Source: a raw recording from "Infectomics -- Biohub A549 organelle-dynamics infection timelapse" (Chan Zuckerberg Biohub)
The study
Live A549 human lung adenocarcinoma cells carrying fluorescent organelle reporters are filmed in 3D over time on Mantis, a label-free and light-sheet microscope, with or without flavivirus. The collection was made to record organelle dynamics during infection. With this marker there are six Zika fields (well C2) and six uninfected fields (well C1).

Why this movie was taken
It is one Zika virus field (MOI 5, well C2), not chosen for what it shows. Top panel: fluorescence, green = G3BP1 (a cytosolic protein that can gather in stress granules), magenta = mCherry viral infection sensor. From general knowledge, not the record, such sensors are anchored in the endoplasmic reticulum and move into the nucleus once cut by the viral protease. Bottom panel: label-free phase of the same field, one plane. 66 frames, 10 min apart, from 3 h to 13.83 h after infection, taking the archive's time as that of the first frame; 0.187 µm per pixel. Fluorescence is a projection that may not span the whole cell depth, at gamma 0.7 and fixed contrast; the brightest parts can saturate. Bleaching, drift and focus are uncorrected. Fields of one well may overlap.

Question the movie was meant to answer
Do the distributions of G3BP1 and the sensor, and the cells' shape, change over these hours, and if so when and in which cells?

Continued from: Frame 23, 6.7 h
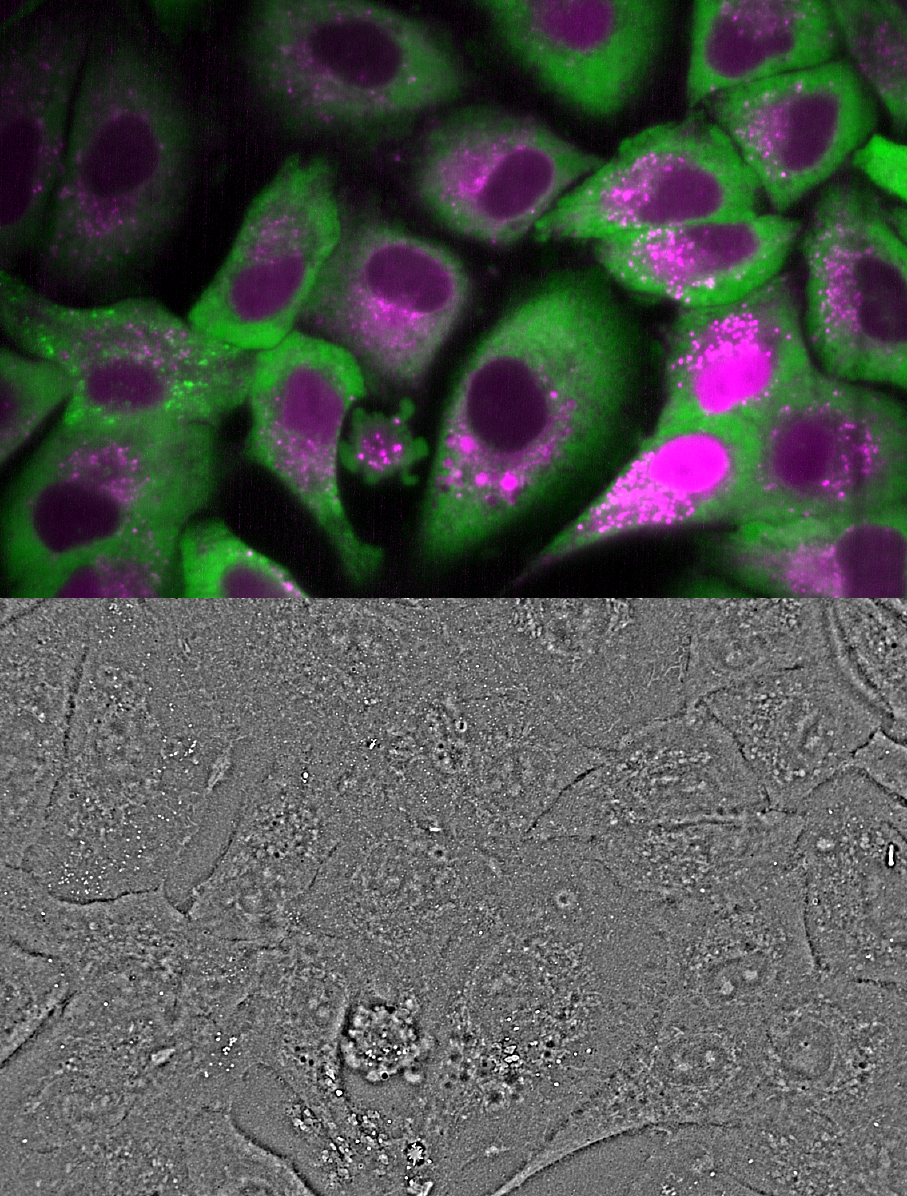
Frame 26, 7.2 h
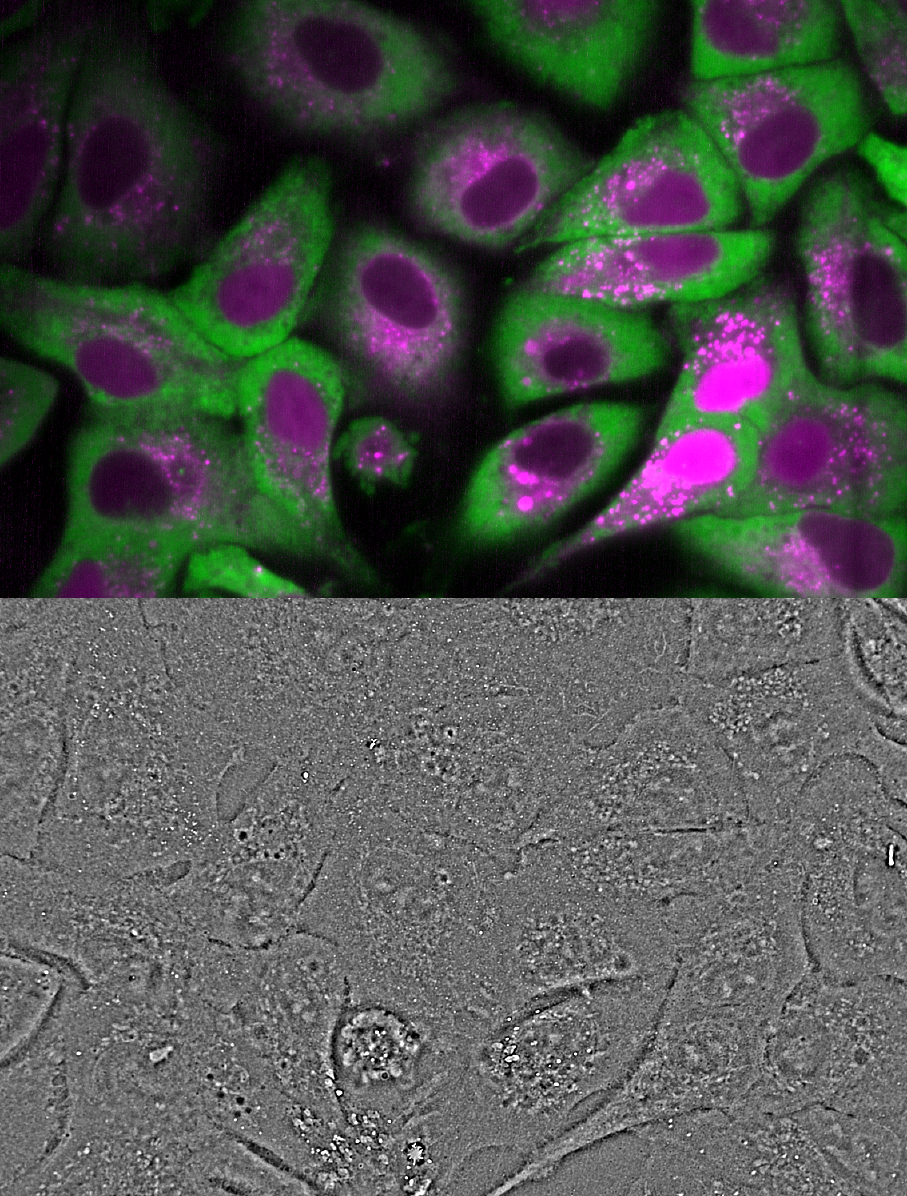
The G3BP1 granules at the left prove transient: they persist at 6.8 h, are gone by 7.0 h, and leave diffuse G3BP1 in a cell that stays spread. If they were stress granules, initiation probably resumed, perhaps through eIF2α dephosphorylation. In other work, hepatitis C virus makes such granules assemble and dissolve repeatedly, but brief non-viral stress fits too. A shift in imaged depth is less likely to hide foci that filled the cytoplasm. That nucleus holds slightly more sensor at 7.2 h, too little to establish cleavage.

The vacuolated cell divides, so its swollen endolysosomal system did not block the cycle. It rounds up by 6.8 h, with retraction fibres and fragments of G3BP1-containing cytoplasm left behind. By 7.0 h it is two ruffled daughters with irregular nuclei, which become smooth by 7.2 h as the daughters respread. The lower daughter inherits most of the large sensor bodies, and both nuclei stay low in sensor. The high-sensor sisters' nuclei remain bright.

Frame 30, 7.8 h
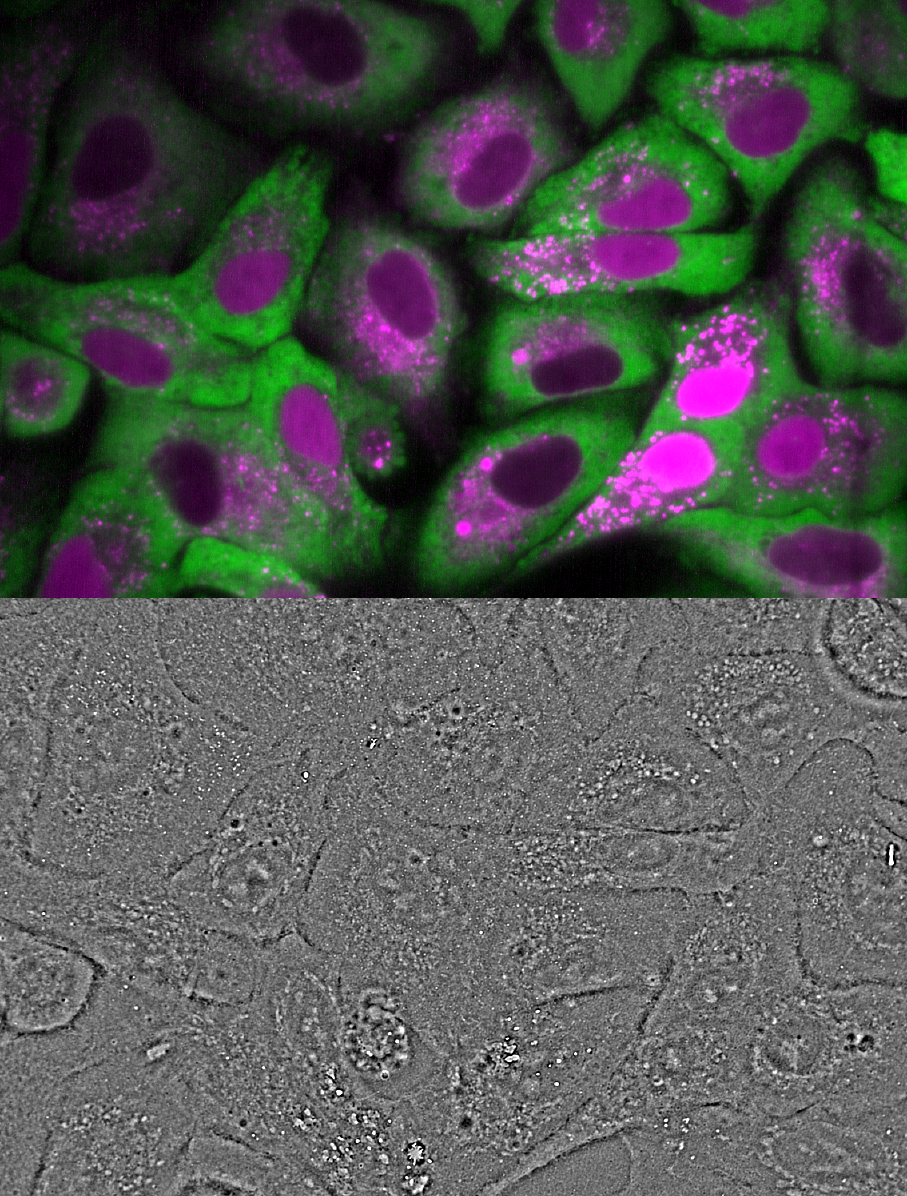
Nuclear sensor now rises clearly in selected cells, the best sign so far of viral protease at work. The cell beside the high-sensor sisters has not divided since 3 h, so post-mitotic import cannot explain its change: its nucleus was low and steady until about 6.3 h, has nearly doubled by 7.3 h and is about 2.5 times brighter by 7.8 h. The pair above the sisters gains about 1.6-fold between 7.0 and 7.8 h, and the lower central daughter starts to rise. Both vacuolated-cell daughters keep dark nuclei, so this is not a change of the whole field. The high-sensor nuclei are saturated.

Those vacuolated-cell daughters settle into G1, and their swollen lysosome-like compartment persists through division. The upper one also carries a large sensor-filled body, clearest from 7.5 h, so inheritance was less one-sided than I suggested, or its smaller bodies have merged. A cell at the top edge probably divides next: it is round with retraction fibres at 7.5 h, ruffled at 7.7 h and flat again by 7.8 h.

The undivided cell beside the sisters also holds a small cluster of phase-dark, G3BP1-free vacuoles, which could be macropinosomes or swollen ER. G3BP1 granules do not return.

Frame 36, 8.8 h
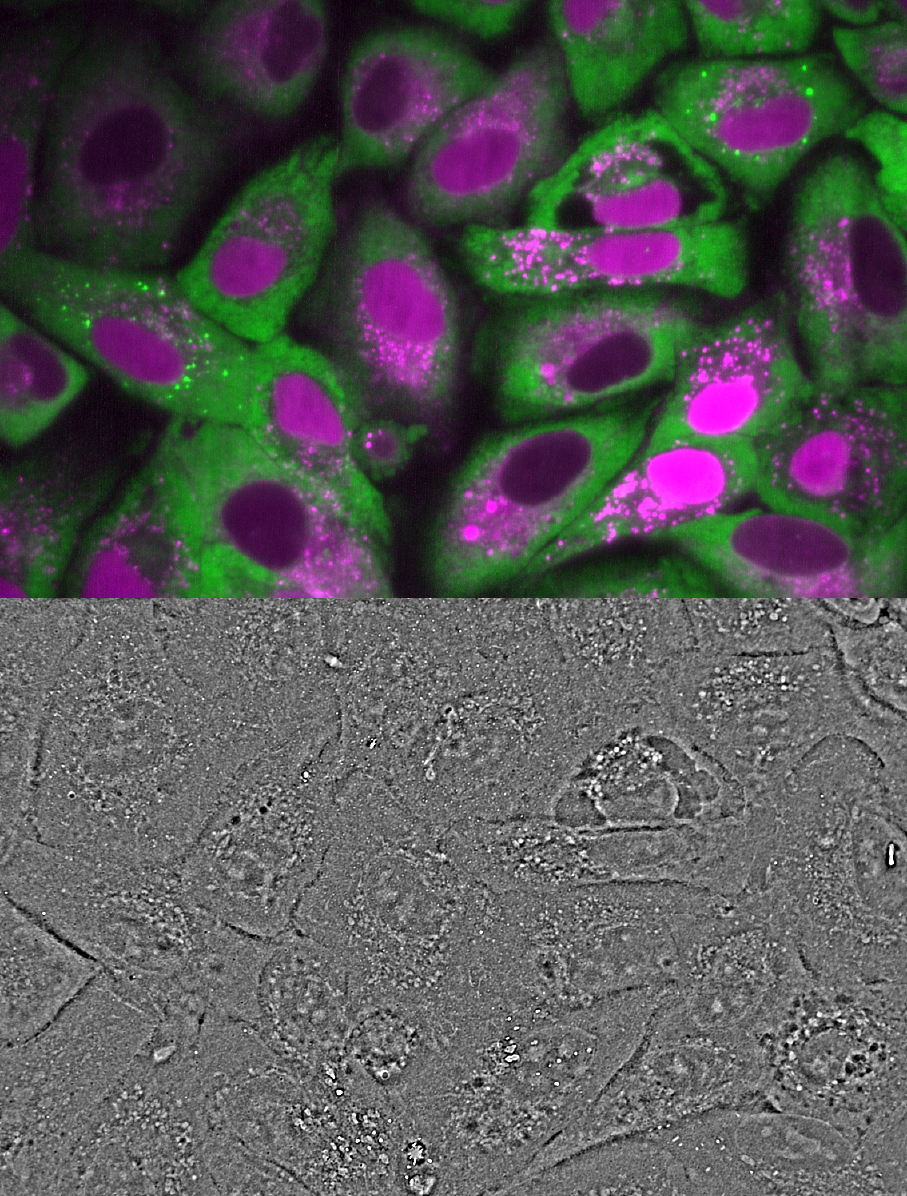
G3BP1 condenses again, now in two cells that both hold moderate nuclear sensor. A spread cell at the left, the one that responded at 6.7 h, shows small granules at 8.3 h that become brighter by 8.5 h and persist. The upper-right cell forms them by 8.7 h, and they are already fewer at 8.8 h. Intermittent PKR activation by viral RNA would fit, but other stresses could too, and many cells with bright nuclei lack granules.

Nuclear sensor about doubles from 7.8 h in the lower central daughter and gains roughly 1.6-fold in the upper, while the vacuolated-cell daughters stay dark. All fields, uninfected ones included, gain a small sensor offset at 8.3 h, but it is far too slight to account for this. The growing, cell-selective rise strengthens the case for viral cleavage.

The upper cell of the neighbouring pair opens large spaces empty of G3BP1 and sensor from 8.5 h, which nearly surround its nucleus by 8.8 h. Dilated ER, as other work reports for Zika (PMC6971992), or merged macropinosomes could explain this. The cell beside the high-sensor sisters gains a ring of phase-dark vacuoles. A low-sensor cell at the top divides between 8.5 and 8.7 h, so cycling continues.

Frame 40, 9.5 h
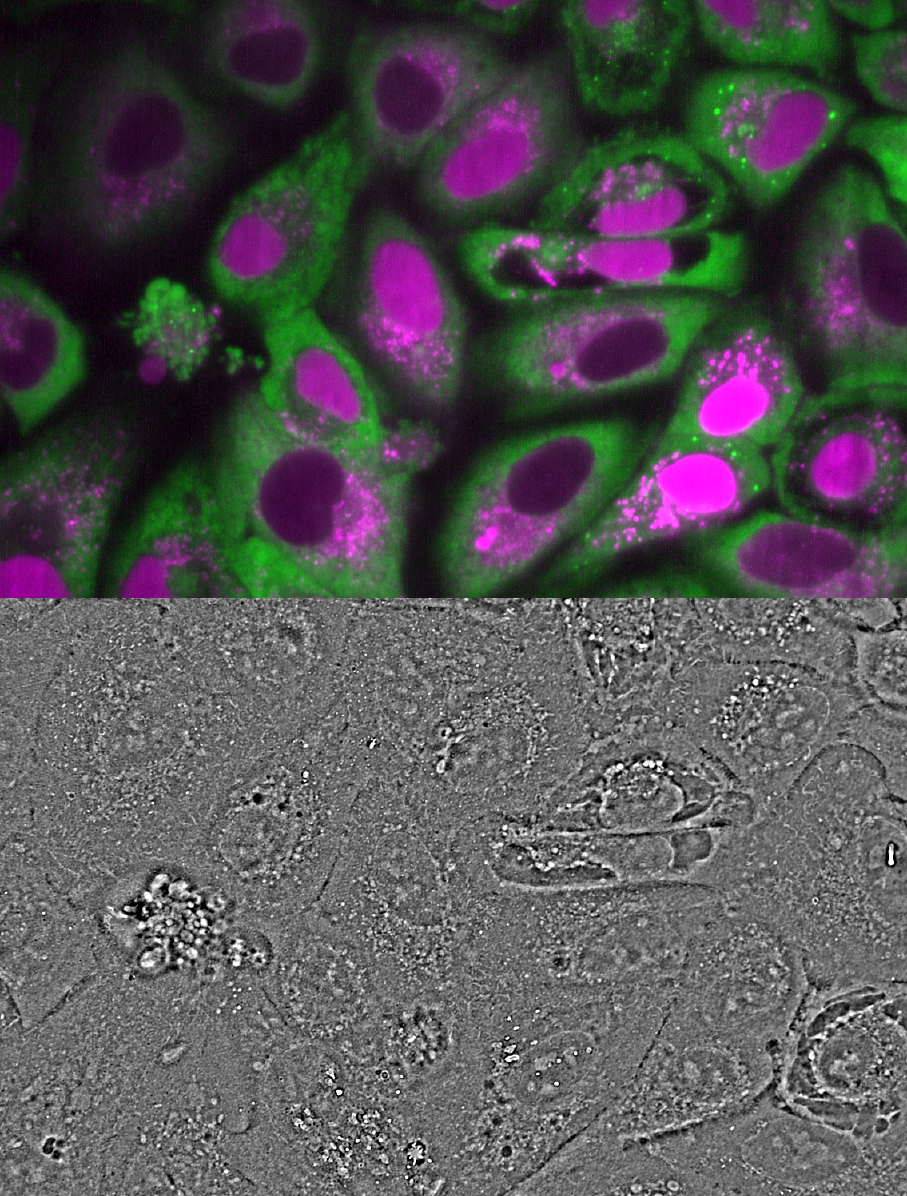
The left-hand cell that carried G3BP1 granules now dies, probably by apoptosis. It is still spread and granule-filled at 9.2 h. By 9.3 h it has pulled into a small blebbing mass with a shrunken nucleus, leaving a piece of cytoplasm behind, and by 9.5 h it is a cluster of blebs. Sustained PKR signalling could link granules to death, but the upper-right cell keeps its granules and survives. The lower high-sensor sister now forms a few granules too.

Large spaces excluding G3BP1 and sensor spread to more cells. The lower cell of the neighbouring pair opens them from 9.0 h, until they flank its nucleus. In the undivided cell beside the high-sensor sisters, crescent-shaped spaces ring the nuclear region, and a cell at the top edge follows. All have bright nuclear sensor, whereas the dark-nucleus daughters of the vacuolated cell lack them, so viral injury is increasingly plausible. Other work describes extensive ER-derived vacuoles in Zika infection (PMC6971992), which fits these large spaces better than macropinosomes do.

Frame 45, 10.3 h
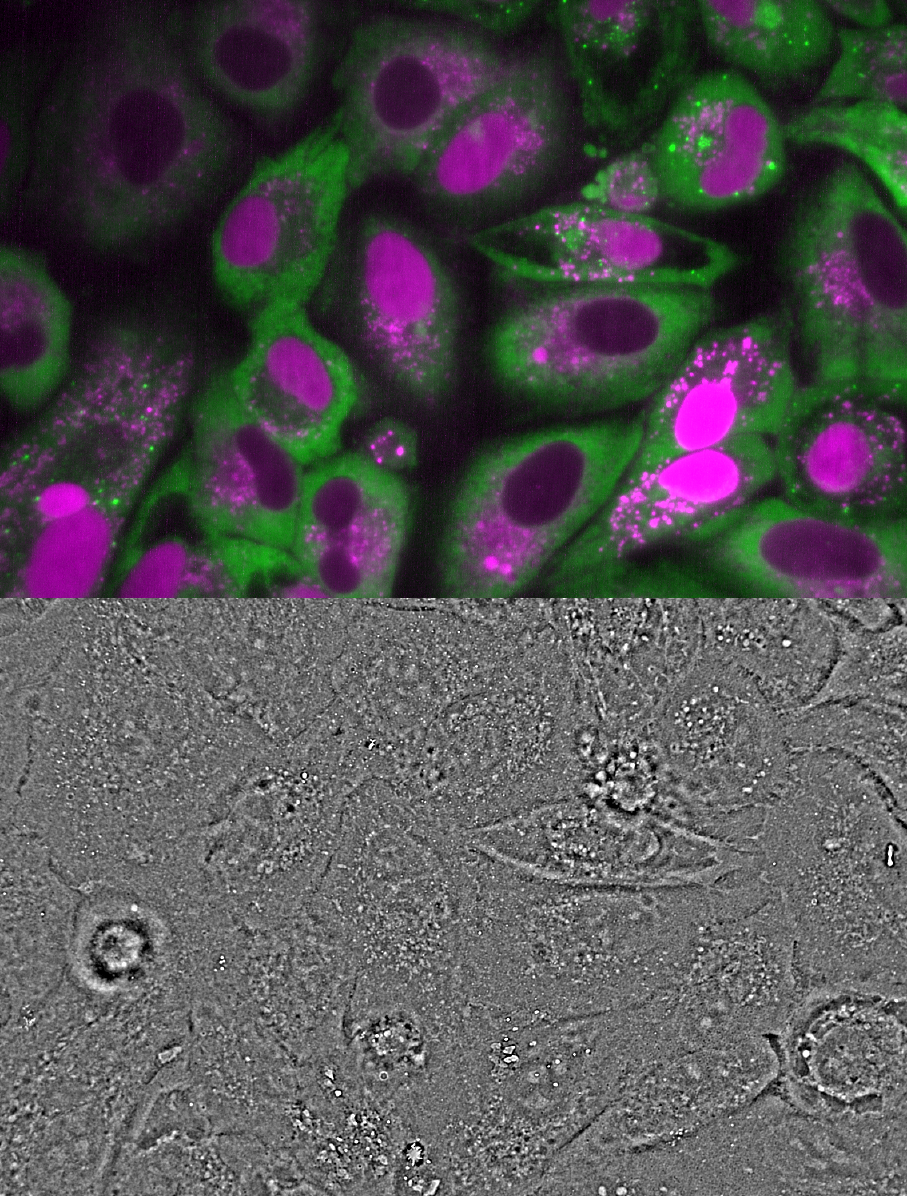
The upper cell of the pair above the sisters now dies, after about an hour and a half of swelling. Its spaces empty of G3BP1 and sensor keep expanding until, at 10.0 h, only a thin rim of cytoplasm surrounds them, with the nucleus pressed into a crescent. By 10.2 h it has collapsed into a small blebbing mass. Other work describes paraptosis-like death from ER-derived vacuoles in Zika infection (PMC6971992). That fits, although the final blebbing also suggests apoptosis. Its sister follows the same path: separate spaces spread along it, its cytoplasm thins to a rim, its nucleus shrinks and G3BP1 foci appear.

Granules do not kill at once. The upper-right cell keeps prominent ones and is alive at 10.3 h, though it contracts and its nucleus indents, perhaps the start of decline; those in the lower high-sensor sister fade.

The large dark-nucleus cell at the lower left divides between 9.8 and 10.2 h, and its daughters' nuclei stay dark. The vacuolated-cell daughters likewise remain dark and free of such spaces, so injury still tracks nuclear sensor.

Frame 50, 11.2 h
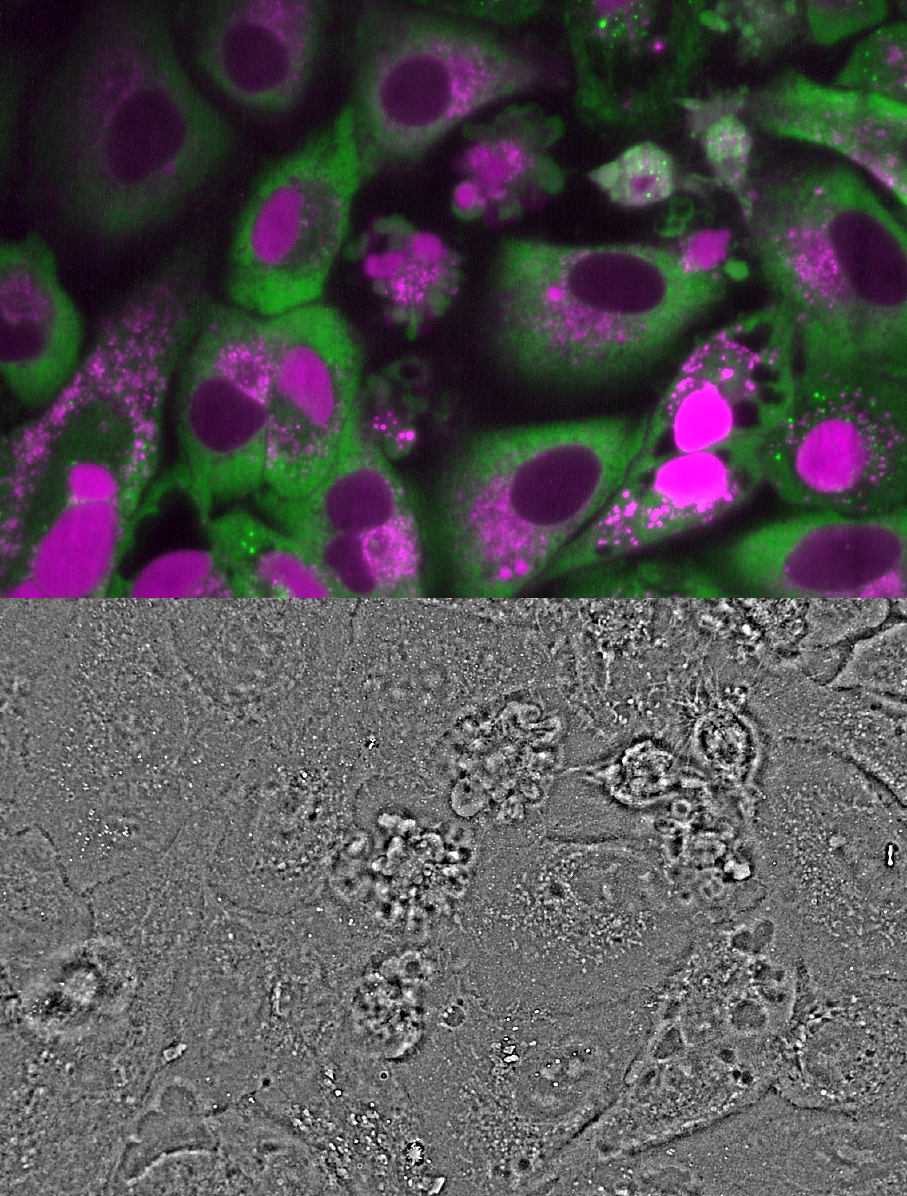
Death now spreads among the cells with high nuclear sensor. The upper-right granule-bearing cell collapses between 10.3 and 10.5 h, under two hours after its granules appeared. Its neighbour at the top edge, which held a few granules and a rounded G3BP1 mass beside its nucleus, breaks into blebs by 11.0 h. The lower high-sensor sister, whose granules faded, still lives. The remaining cell of the pair above the sisters shrinks gradually, then collapses by 11.2 h into a compact, sensor-filled remnant.

Two central cells die almost together. One indents its nucleus by 10.8 h and opens a few empty spaces by 11.0 h; the other is still spread then, without obvious vacuoles. By 11.2 h both are clusters of blebs with sensor in several compact bodies, which fits apoptotic nuclear fragmentation. Extensive vacuolation is therefore not a necessary prelude to death.

Vacuolation also goes both ways. The high-sensor sisters begin vacuolating by 10.5 h, and large G3BP1-free spaces, matching round vacuoles in phase, flank their nuclei by 11.2 h. In the undivided cell beside them, the spaces that ringed its nucleus shrink away and a few G3BP1 foci appear. Dark-nucleus neighbours stay spread, strengthening the link between probable viral protease activity and injury, without proving it.

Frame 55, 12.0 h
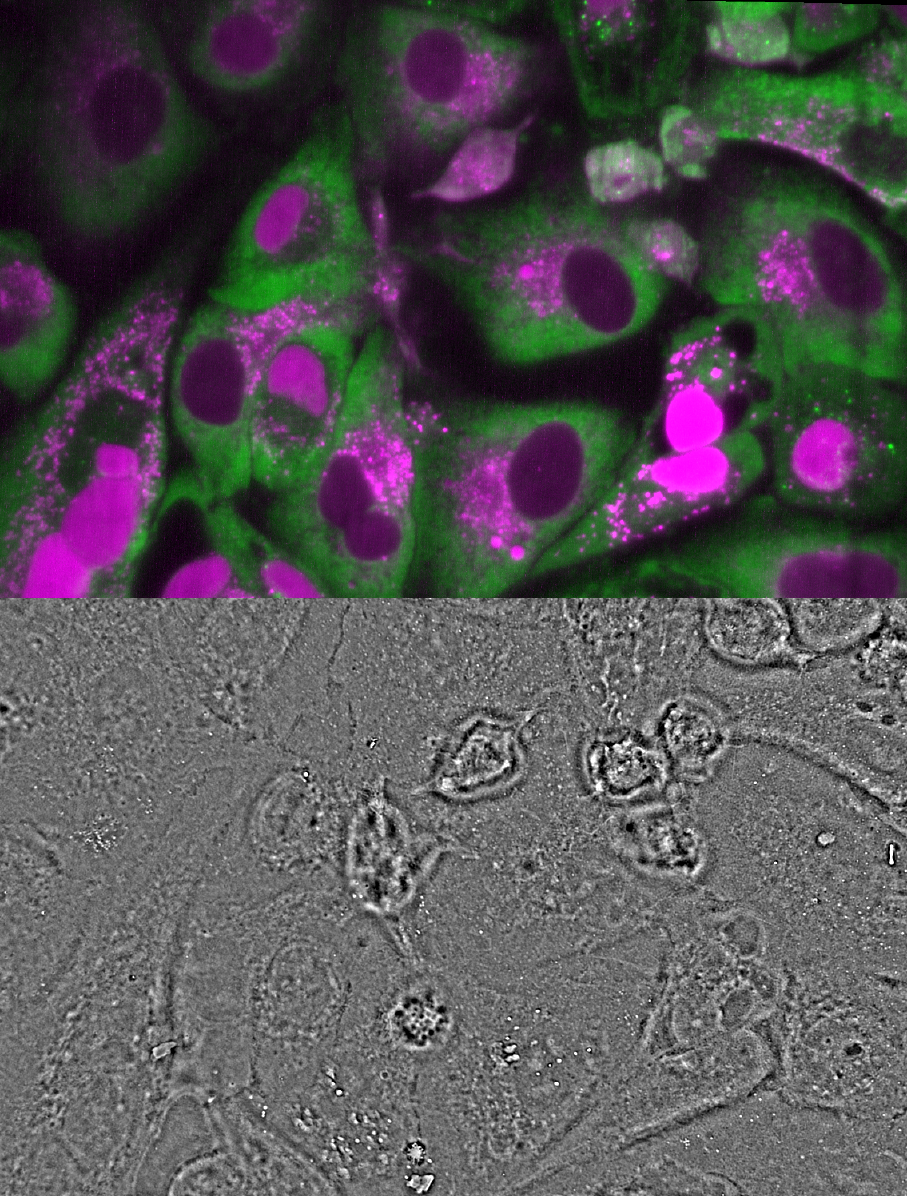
The two central dying cells pass from violent blebbing into the quiet late stage of apoptosis. By 11.3 h their compact sensor bodies have given way to diffuse signal and puncta, probably because the nuclear fragments lost their barrier and soluble mCherry mixed through the cell. Both still bleb at 11.7 h, but by 12.0 h they are shrunken and angular, drawn out along residual attachments. The last cell of the pair above the sisters follows a similar course: the remnant I described at 11.2 h was not its end state, since it breaks into blebs by 11.3 h and becomes a smooth small body by 11.8 h. Apoptotic execution thus probably followed vacuolation.

The high-sensor sisters survive. In the upper one, a row of small vacuoles gives way to fewer, larger ones, suggesting fusion, so vacuolation does not kill at a fixed delay.

The bilobed-nucleus cell extends into the space left by dead neighbours. Most dark-nucleus cells stay spread and dark, but nuclear sensor starts to creep up in two low-sensor cells at the top, daughters of the 8.7 h division, which could be infection taking hold late. No cell newly fills with G3BP1 granules.

